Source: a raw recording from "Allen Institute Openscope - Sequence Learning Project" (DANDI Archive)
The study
Head-fixed mice on a running wheel passively watch three 2 s natural movie clips (A, B, C) while a multi-plane two-photon microscope images four visual cortical areas at two depths each. Random-order sessions come before and after training with the fixed sequence A-B-C. The authors ask whether cortical neurons come to predict a learned sequence, and whether this is common to several areas.

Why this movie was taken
It is one of many recordings, not chosen for what it shows. Awake male mouse 695164 (142 days; Cux2-CreERT2;Camk2a-tTA;Ai93) has GCaMP6f in upper-layer excitatory neurons, brighter when a cell fires. Anteromedial visual cortex (AM), 175 µm deep, 47 min into a training session (repeats 470-480 of 500; one earlier training session on record). Left: fluorescence. Right: the same field as dF/F against each pixel's median in this clip, black 0% to white +16%; flickering speckle is noise. 142 frames over 59.32 s, about 0.42 s apart, each averaging 4 raw frames, so fast events are blurred; smoothed and motion-corrected. Pixels 1.2 µm. Clips run back to back: A from -1.2 s, B 0.8 s, C 2.8 s, A 4.8 s, and so on. Running speed is 0 except about 30-42 s (3 s means 4, 17, 12, 4 cm/s).

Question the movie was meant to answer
Does activity of AM neurons change over the clip, in which cells, and is it related to the movie clips or to running?

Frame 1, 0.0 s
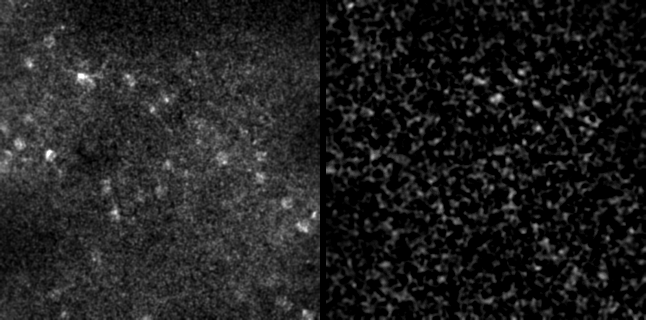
These are upper-layer excitatory neurons of area AM, a higher visual area, in an awake mouse sitting still about 1.2 s into clip A. Spikes open voltage-gated calcium channels, and calcium binding brightens GCaMP6f. The indicator decays over hundreds of milliseconds, so it reports recent firing rather than single spikes. Resting fluorescence shows a few dozen scattered cell bodies, some ring-like because the indicator is largely kept out of the nucleus, over a haze that is probably dendrites and axons. The broad dark areas may lie beneath surface vessels or hold fewer labelled cells.

AM neurons receive input from primary visual cortex, other cortical areas and higher-order thalamus. In other studies, mouse visual cortical activity also varies with running and arousal. After hundreds of A-B-C repeats, a cell could respond to one clip, adapt, anticipate the next clip, or follow behavioural state. The later run offers a comparison, though one bout cannot separate locomotion from arousal.

At present the population looks quiet. A bright cell body says little about firing, since expression and baseline calcium also set its brightness. In dF/F, one small patch overlies a labelled soma in the upper middle of the field and may be weak activity, but it barely exceeds the speckle and needs to persist.

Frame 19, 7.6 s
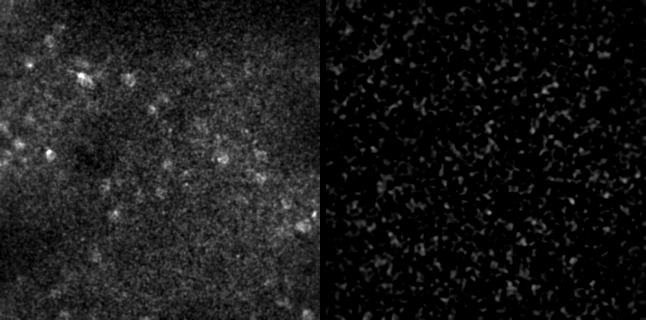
One neuron, its soma cut off by the left edge of the field, fires at the start of both clip Bs seen so far while the mouse sits still. Its cell body brightens in raw fluorescence and reaches the top of the dF/F scale at 0.8 and 1.3 s, just as the first B begins and 0.5 s later, and a weaker signal returns at 7.2 s, 0.4 s into the second B. Each time it fades within about a second, as expected if a short burst of spikes let calcium in and pumps and buffers then cleared it. Movement at the edge is unlikely, since the tissue stays in register and other cells along that edge show no matching change.

The other somata stay near baseline across B, C, A and into the next B, so activity here looks sparse. By 7.6 s, 0.8 s into that B, the edge cell is already silent again. Two events at the same point of the cycle suggest a link to the change from A to B, but late-A drive, B onset and chance cannot be told apart yet, and learned prediction is not shown.

The possible weak activity noted at 0 s did not persist and was probably noise.

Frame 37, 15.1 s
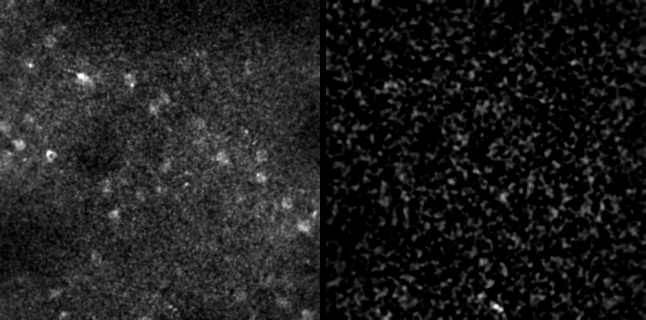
Two, possibly three, AM structures become active one after another while the mouse stays still, so activity remains sparse and unsynchronised. At 8.8 s, as B gives way to C, a dim soma below the dark central-left area brightens in raw fluorescence and fills a compact patch in dF/F. It is back at baseline in the next frame, which fits a brief burst of spikes. Each frame averages about 0.4 s, so late-B and early-C firing cannot be separated.

At the third change from A to B, the left-edge soma active at 0.8 and 7.2 s fires again. Its signal starts at 12.6 s, about 0.2 s before B, peaks at 13.0 s, 0.2 s into B, and is fading at 13.5 s. That makes three of three such changes. A peak just after onset fits a B response, while the early start leaves late-A drive or anticipation open, within the limits of the frame averaging.

At 15.1 s, about 0.3 s into C, a small elongated spot near the bottom of the field brightens. It is narrower than most somata, so it may be a dendrite or part of a cell, and it needs to persist. Most labelled somata show no clear change.

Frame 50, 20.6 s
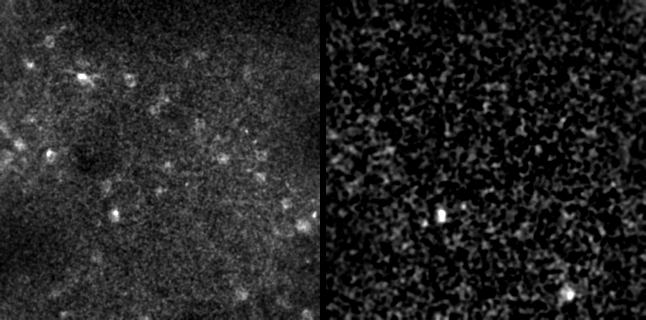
Three AM neurons fire during the fourth clip B while the mouse sits still, the fullest activity so far though still a small minority of cells. At 19.4 s, 0.6 s into B, a central soma and a faint soma near the lower right brighten together in raw fluorescence and saturate dF/F. The central cell is at baseline in the next frame. The lower-right cell grows stronger at 19.8 s, falls to near baseline at 20.2 s, and is bright again at 20.6 s. Resting somata keep their appearance throughout, so this looks like two separate bursts rather than one slow decay.

By 20.6 s, 0.3 s before C, a well-labelled soma below the dark central-left area has also brightened. It lies about 40 µm from the cell active at 8.8 s, so it is a different neuron, and a shared late-B preference cannot be claimed. Each of the three cells has fired in one B clip only, so tuning is not shown.

The left-edge cell shows at most a faint rise around this A-to-B change, its first near-miss in four.

The narrow spot seen at 15.1 s was gone by 16.0 s, so it remains unconfirmed as neuronal activity. Most other somata show no clear change.

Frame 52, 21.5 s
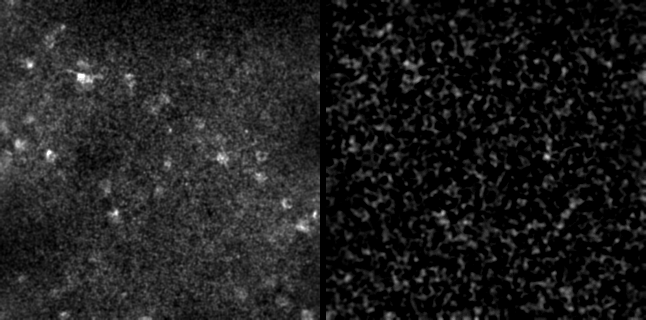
A small group of AM neurons is briefly active together as B gives way to C, then falls quiet while the mouse sits still. At 21.0 s, about 0.1 s into C, the two late-B somata remain bright in dF/F. The lower-right one is slightly brighter than at 20.6 s after having dropped to near baseline at 20.2 s, so it has fired again rather than still clearing its first burst.

A soma at the bottom edge also brightens in raw fluorescence and dF/F, as does a cut-off structure at the right edge, which is less certain. By 21.5 s the lower-right and bottom-edge signals are nearly gone, with only weak traces elsewhere, which fits firing stopping and calcium being cleared. Resting somata look the same in both frames, so a focus shift does not explain the shared drop.

This is the most co-activity noted so far, though most somata stay near baseline. Shared input around the B-C change could explain it, but late-B responses, C onset, anticipation and chance remain possible. Running cannot be the cause.

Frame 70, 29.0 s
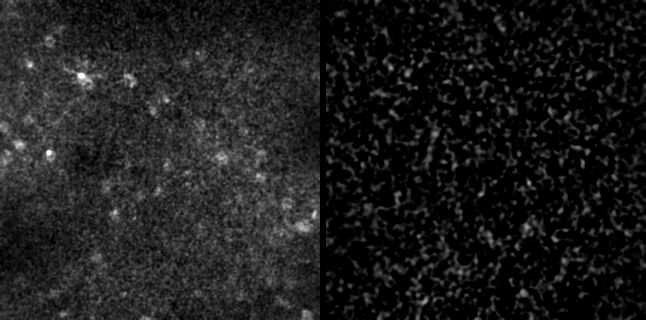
AM neurons fire one at a time from clip C through the next A, B and C while the mouse sits still, and the strongest burst falls late in A. At 24.4 s, 1.5 s into A, the lower-right soma that fired in the last B saturates dF/F, with part of a thin process lit beside it, and it is fading by 24.8 s. The same cell has now fired in B and in A, which argues against preference for one clip.

At 24.8 and 25.2 s, from just before B to 0.3 s into it, the left-edge cell saturates dF/F again. It has been clearly active at four of five A-to-B changes, so a link to this point of the sequence is more plausible, though B onset and late-A drive remain unseparated.

Three other cells fire once each. A soma just above the bright upper-left neuron is active at 21.9 s, 1.0 s into C. A bottom-edge soma brightens at 26.5 s, 0.4 s before C; it lies about 100 µm from the one active at 21.0 s, so it is another cell. At 27.8 s, mid-C, a well-labelled soma left of the dark area brightens. The B-C co-activity was not repeated as a group, and early A at 29.0 s finds the population quiet before running begins.

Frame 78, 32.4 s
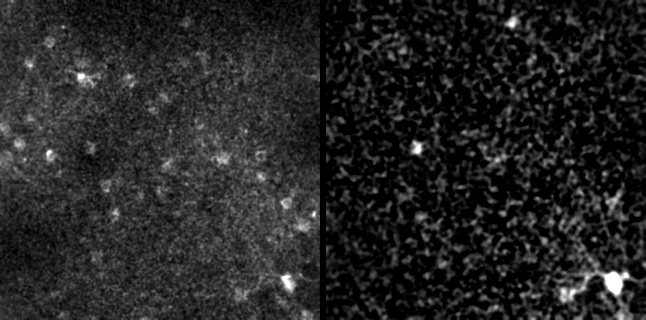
As the mouse starts to run, AM activity stays confined to a few cells, but more of them fire within a few seconds, and one fires hard enough to light up its processes. At 32.4 s, 1.5 s into B, a soma near the lower-right corner saturates dF/F and branches appear around it, probably dendrites filled with calcium by back-propagating spikes. The smaller patch beside it is the lower-right soma that fired at rest at 19.4 and 24.4 s, now weakly active. A faint soma at the top of the field is active too.

Before this, an upper-left soma brightens at 29.4 s, early in A, and a different lower-right soma flashes at 30.3 s. The left-edge cell is active from 30.3 s, 0.6 s before B, and strongest at 31.1 s, 0.2 s into B. Its early rise cannot be a response to B itself, so late-A drive, anticipation or running must be considered, while its peak again follows B onset.

A dim soma inside the dark central-left area rises weakly at 29.9 and 31.6 s and strongly at 32.0 s, so that area does contain labelled neurons. Most cells remain quiet, so running does not recruit the population as a whole.

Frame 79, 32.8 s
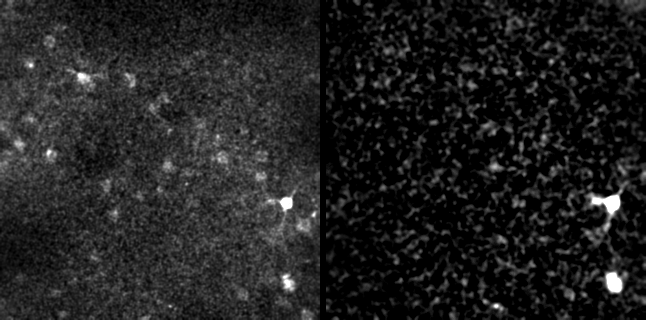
A second AM neuron now fires strongly, just above the first, as B gives way to C and the mouse is running. Its ring-like soma showed at most a faint rise at 32.4 s. By 32.8 s it is filled and bright in raw fluorescence, with a thick process to one side and thinner ones above and below lit in dF/F. Such a fast, large rise suggests a burst of spikes, with calcium entering the proximal dendrites as well as the soma.

The first neuron is already recovering: its soma is dimmer in raw fluorescence, though still saturated in dF/F, and its branches have faded. Thin dendrites usually clear calcium faster than somata because they have more membrane per volume.

The dark-area and top somata have returned to baseline, so activity remains limited to a few cells. Late-B drive, anticipation of C, running or arousal, and chance could each explain the two strong events; direct coupling between these neighbours is not shown.

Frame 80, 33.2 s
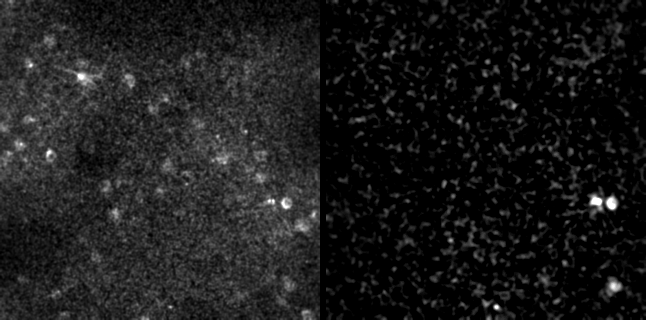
The two strong bursts are ending about 0.4 s into C, even as the mouse continues to run, and no other soma has clearly joined in. The second neuron's cell body has dimmed to a ring in raw fluorescence, and its thin processes above and below have dropped out of dF/F while the soma stays bright. That repeats the faster dendritic clearance seen in the first neuron, whose soma is now well below saturation. Both probably fired briefly and then stopped or slowed.

The patch beside the second soma behaves differently. It still saturates dF/F and now stands apart from the soma, with a faint fringe and two small bright points in raw fluorescence. The thick process noted at 32.8 s may therefore have included a neighbouring small cell body active at about the same time, although a wide dendrite still holding calcium remains possible.

A spot near the bottom edge persists across both views but is smaller than a soma, so it may be a process.

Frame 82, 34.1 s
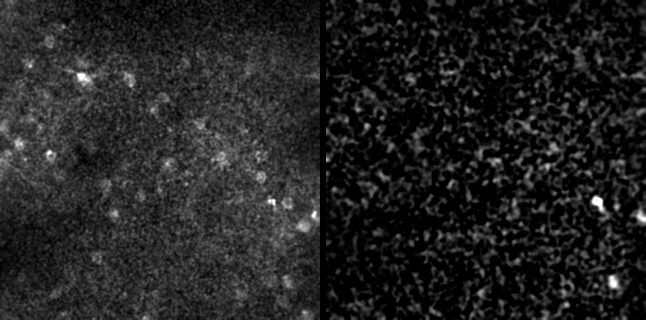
The second strongly active neuron has fallen quiet by 33.7 s, while the small structure beside it stays saturated through 34.1 s, 1.2 s into C. A dendrite of that neuron would be expected to clear calcium before its soma, so this supports a separate cell or another neuron's process, firing longer or clearing more slowly, over the thick-process reading at 32.8 s.

The first neuron, near the lower-right corner, drops close to baseline at 33.7 s and is bright again at 34.1 s, which is most simply a second, weaker burst, now in clip C. A structure cut off by the right edge also brightens at 34.1 s; it is far from the one noted at 21.0 s and so a different cell or process.

Tissue movement is a weaker alternative for these quick changes, because resting somata keep their positions and sharpness and the branches of the bright upper-left neuron vary no more than they did at rest. The slightly raised dF/F texture across the field at 34.1 s, possibly neuropil activity, is also within the range seen before running. The bottom-edge spot did not persist.

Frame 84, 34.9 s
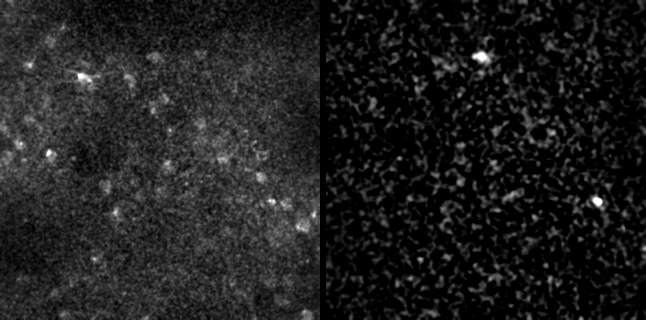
One further AM neuron becomes active as C gives way to A, while overall firing stays confined to a few cells during the fastest part of the run. A soma at the top of the field is at baseline at 34.5 s and saturates dF/F at 34.9 s, right at the start of A, with a short extension that may be a proximal dendrite. It lies about 50 µm from the top soma noted at 32.4 s, so it is a different neuron. The frame averages about 0.4 s across the change, so late-C drive, anticipation of A and a fast response to A cannot be separated from one event.

The first neuron and the right-edge structure drop to near baseline by 34.5 s. Falls of this speed, to a third or less within one frame, are usual for bursts in this recording at rest as well, so they fit calcium clearance after the second burst of 34.1 s and give no reason to invoke movement.

The small structure stays saturated throughout, so it is probably still firing.

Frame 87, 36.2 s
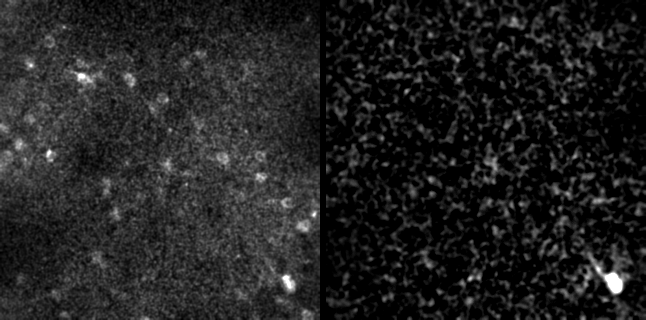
One AM neuron near the lower-right corner fires strongly 1.3 s into clip A, while the rest of the population is quiet and the mouse is still running. Its soma, barely visible at 35.8 s, is bright in raw fluorescence at 36.2 s and saturates dF/F, with a straight process lit beside it. That process is probably a proximal dendrite loaded with calcium by back-propagating spikes. Neighbouring somata keep their resting brightness, so a focus shift is unlikely.

Its position matches the neuron that burst at 32.4 s to within a few micrometres, so it is almost certainly the same cell. It has now fired late in B, in C and late in A, which argues against preference for one clip. All of its bursts so far fall within the run, so a link to running or arousal is possible, though one bout cannot show it.

The small structure above it stops firing: its signal shrinks at 35.3 s, is weak at 35.8 s and nearly gone at 36.2 s. That gradual decay looks like calcium clearance. The top soma is back at baseline by 35.3 s, too brief to show a sustained response to A.

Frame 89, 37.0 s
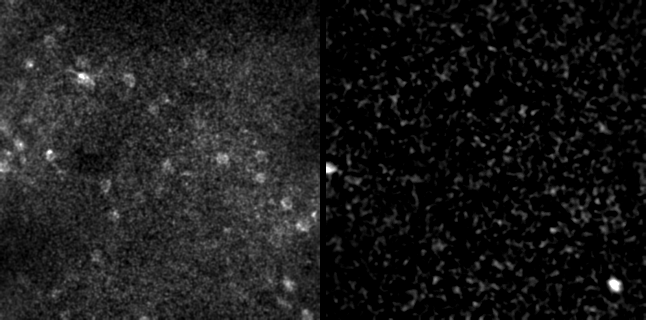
A cut-off soma at the left edge fires as A gives way to B, while the neuron near the lower-right corner recovers and the mouse keeps running. The edge soma, at baseline at 36.6 s, brightens in raw fluorescence and saturates dF/F at 37.0 s, 0.1 s into B. It has now been clearly active around six of the seven A-to-B changes seen, both at rest and during running, and at no other time. That makes a link to this part of the sequence strong and makes running an unlikely requirement. Late-A drive, anticipation and B onset remain unseparated, because the order never varies. Edge movement is unlikely, since the tissue stays in register and nothing else along that edge changes.

The lower-right neuron's process drops out of dF/F by 36.6 s, while its soma dims and its patch shrinks through 37.0 s. This gradual recovery fits calcium clearance after a burst in late A. Other somata show no clear change.

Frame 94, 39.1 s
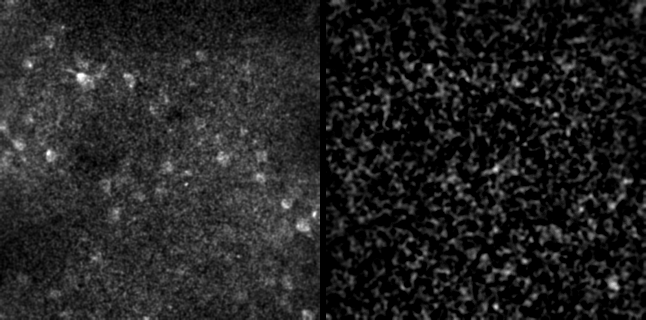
Three AM neurons in the lower right are active midway through B while the mouse runs, and one of them has burst again. The lower-right neuron, back at baseline at 37.4 s, saturates dF/F at 37.9 and 38.3 s, 1.0-1.4 s into B, then drops out apart from a weak patch at 39.1 s. Its calcium from late A had cleared first, and resting somata keep their positions and sharpness through these frames, so a second burst explains this better than a focus shift.

At 37.9 s a faint soma up and to the left of it, not seen active before, brightens in raw fluorescence and dF/F. Its signal shrinks at 38.3 s and is nearly gone at 38.7 s, which fits a brief burst. A smaller, weaker patch below appears only at 37.9 s and lies on the soma that fired strongly at rest at 19.4-19.8 s, 0.6-1.0 s into B, and again at 24.4 s. With 32.4 s it has now been active in three B clips, but also in A, so a broad preference for B is only a possibility.

Early C brings no clear new activity.

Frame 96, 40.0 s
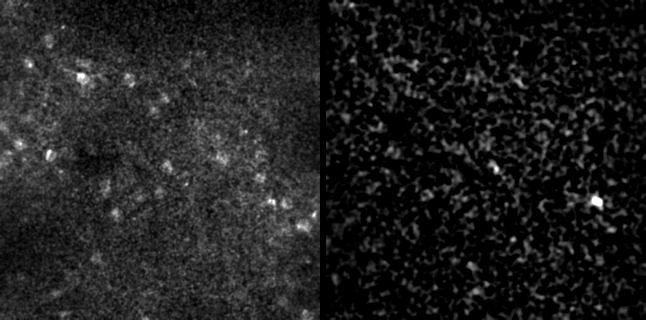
The small body beside the second strongly active neuron fires again in clip C while its neighbour stays quiet and the mouse slows. It is near baseline at 39.1 s, then saturates dF/F at 39.5 s, 0.7 s into C, and still does at 40.0 s. In raw fluorescence it shows the same two small bright points as at 33.2 s, so it is probably the same structure. The neighbouring soma keeps its resting brightness throughout, which argues further against the thick-process reading of 32.8 s and against a focus shift.

This structure has now been active in both C clips during the run, and for longer than most events here, but was not noted in the earlier C clips at rest. A response to C that is enhanced by running or arousal could explain this, as could chance; two repeats cannot decide.

A weak patch over a central soma at 40.0 s needs to persist. Other somata show no clear change, and the lower-right neuron's residual signal is gone.

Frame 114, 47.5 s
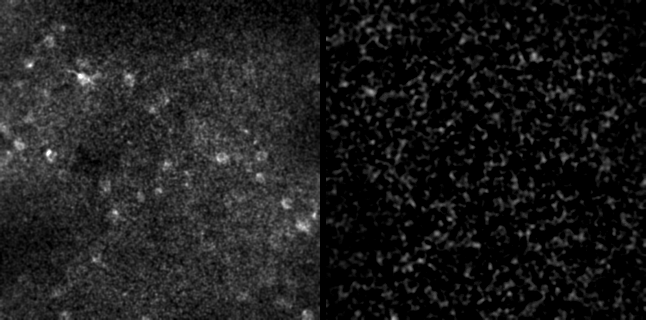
AM falls largely quiet once the mouse stops running, with one clear burst at rest in the next clip C. The small structure beside the second strongly active neuron is still saturated at 41.2 s, 0.3 s into A, but its patch has shrunk and its two bright points have faded in raw fluorescence. It is near baseline by 42.5 s, as expected when firing ends and calcium is cleared. A thin process in the upper right also lights up at 40.4 s and is fading at 40.8 s, probably a dendrite or axon carrying calcium late in C.

The small structure stays silent through the first C at rest after the run, as it did in the C clips before it. Clip C alone therefore does not drive it. This fits a C response that needs running or arousal, but also activity tied to running and unrelated to the clip, and one bout cannot decide.

At 45.4 and 45.9 s, 0.5-1.0 s into that C, the soma just above the bright upper-left neuron brightens in raw fluorescence and dF/F. It also fired 1.0 s into C at 21.9 s, but not in most other C clips.

The central soma's weak patch did not persist. The left-edge cell shows at most a faint rise at 42.9 s, as B begins. Resting somata remain visible, so lost focus does not explain the quiet.

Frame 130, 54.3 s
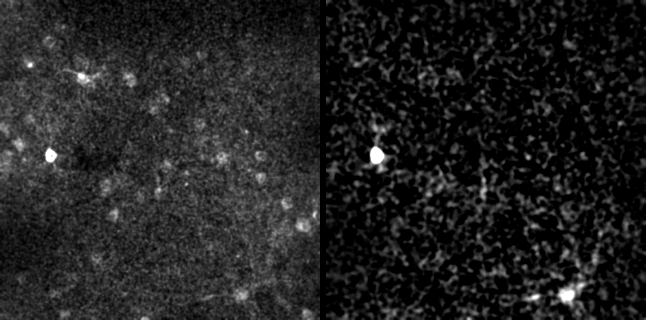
AM becomes active again after the quiet spell, ending with two neurons bursting in clip A while the mouse sits still. The well-labelled soma left of the dark area shows a weak dF/F patch at 53.0 s, 0.1 s into A, builds up at 53.4 s, and is saturated at 53.8 and 54.3 s, having filled from a ring to a bright body with short processes lit beside it. This slow climb suggests sustained firing through A. At 54.3 s, 1.4 s into A, a soma near the bottom right is also bright, with thin processes on either side, probably dendrites carrying calcium. It is the neuron that fired at 19.4-21.0 s in B and at 24.4 s, 1.5 s into an earlier A, with part of the same process lit; it is not the one active at 36.2 s. Strong firing therefore does not require running. A faint process beside a central soma needs to persist.

The left-edge cell saturates at 48.8 and 49.2 s, from just before B to 0.3 s into it, making seven of nine A-to-B changes. Its peak straddles B onset, so late-A drive, anticipation and B onset stay open.

Brief, weak activity also appears in a lower-left soma in B and in the dark-area soma in C.

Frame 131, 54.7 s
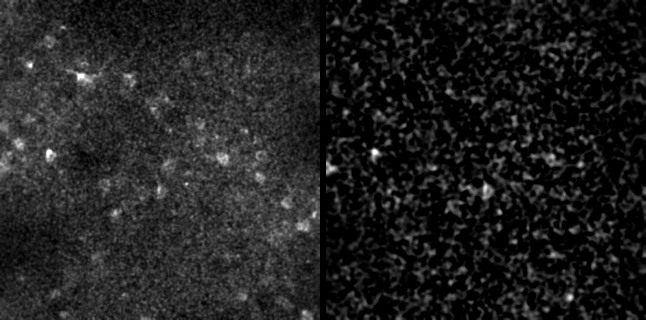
Two AM neurons stop or sharply reduce firing as clip A ends, while a central one becomes weakly active and the mouse sits still. The soma left of the dark area returns from a filled body to a ring in raw fluorescence and keeps only a small dF/F patch. The lower-right soma is nearly at baseline, and both cells' processes have gone. In the lower-right cell the soma keeps about a third of its rise while the processes lose almost all of theirs, which fits the faster clearance expected in thin dendrites. A loss of this size in 0.4 s is usual for bursts in this recording, and resting somata look unchanged, so no focus shift is needed.

The left-edge cell shows a compact patch about 0.2 s before B, weaker than at 48.8 s. This makes eight of ten A-to-B changes. The frame averages about 0.4 s, so late-A drive, anticipation and the first moments of B all remain possible.

The faint process beside the central soma gives way to a partial, ring-like patch over the cell body. This is the soma that flashed at 19.4 s in B, so weak firing there is plausible.

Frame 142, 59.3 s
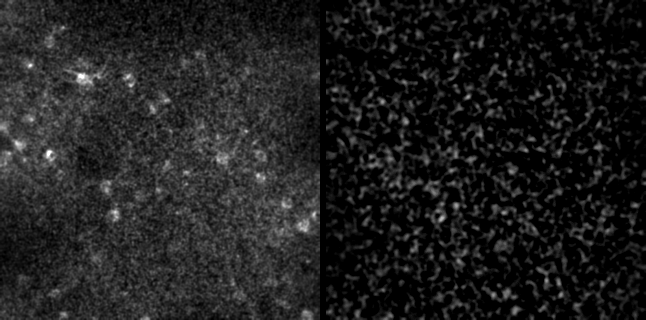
AM returns to sparse, mostly silent activity through the last B and C while the mouse sits still. The left-edge cell is still active at 55.1 s, 0.2 s into B and slightly stronger than just before it, and is near baseline by 55.5 s with the central soma. Its activity around this A-to-B change was therefore real but weaker than at most others, and again straddled the start of B.

A small, faint lower-right patch stays at the same place from 57.6 to 58.9 s, mid-to-late C, and is gone by 59.3 s. Persistence over four frames, with a slight rise in raw fluorescence, favours weak activity over noise. At 59.3 s, 0.4 s into A, the soma below the dark area that fired in late B at 20.6 s shows at most a faint ring in dF/F, too weak to count as firing.

Faint dF/F rises across the field at 58.1-58.5 s by no more than it did several times earlier at rest, so it may be neuropil activity or an imaging change. Overall, individual cells change over the recording; the left-edge cell's link to A-to-B is the most repeatable, while one run cannot establish running modulation or learned prediction.

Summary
Upper-layer excitatory AM neurons load with calcium when they spike, and GCaMP6f brightens, then fades as calcium is cleared. Over 59 s, sparse, brief firing passed between a few cells while most labelled somata stayed near baseline. At rest, a left-edge cell fired near A-to-B changes (0.8-1.3, 7.2, 12.6-13.0, 24.8-25.2 s). A lower-right cell burst in B and late A (19.4-21.0, 24.4 s), and four structures were active together around B-to-C (21.0 s). During the run, bursts were more frequent, about 20 event onsets in 12 s against 22 in the other 47 s, and lower-right neurons fired hard enough to show probable dendrites (32.4, 32.8, 36.2 s). A small structure beside one stayed active for seconds (33.2-35.3 and 39.5-41.2 s). Resting cells stayed in register and in focus throughout, so quick drops and returns (33.7-34.5, 37.0-38.7 s) most simply reflect repeated bursts. After the run AM was mostly quiet, with one upper-left soma active at 45.4-45.9 s, until two neurons burst at rest in A (54.3 s).

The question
The movie answers this partly. Activity clearly changes in individual cells. The only firm clip link is the left-edge cell, clearly active at eight of ten A-to-B changes (also 30.3-31.1, 37.0, 48.8-49.2 and 54.7-55.1 s), at most faintly at the other two (18.9, 42.9 s), and at no other time. Late-A drive, anticipation and B onset cannot be separated because the order is fixed. No other cell is reliably tied to a clip. More cells fired during the run, but there was one bout, and strong firing at rest (24.4, 54.3 s) shows running is not required. In other recordings, AM cells on average lowered their activity with running during visual stimuli, with many exceptions [PMC8967903]. Silence here is not proof of no spikes: in this mouse line, images like these miss most single spikes [PMC8060029]. Learned prediction is not tested.

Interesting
First, the left-edge cell usually peaks from 0.1 s before B to 0.5 s after, though at 30.3 s it rose 0.6 s early. In two other recordings of this mouse, made while it ran, a cell at the same place with the same process fired only during clip A, in fixed and in random order (six and seven of ten A clips). A drive from A is therefore likely. Why it comes about 2 s later here is open: behavioural state, a changed response, or clip labels offset between recordings. I am sure of the locking, unsure of its cause. Omitting B, or checking the clip timing in the raw file, would test it.

Second, the small structure has two bright points, is narrower than a soma, and stays bright for about 2 s. It was active in both C clips during the run and in none of the eight at rest. In the same two other recordings it was also active during A, B and grey, so a C response is unlikely and a link to running more plausible. It is probably a dendrite of another neuron or a small part of a cell. A z-stack and repeated running bouts would settle both points.

Third, fine processes lose signal before their somata, most cleanly at 54.3-54.7 s, where the soma kept about a third of its rise and the processes almost none. Faster dendritic clearance after back-propagating spikes is likely. In the strongest bursts the somata exceed the display range, so their decay cannot be compared. Faster imaging at lower gain would measure it.

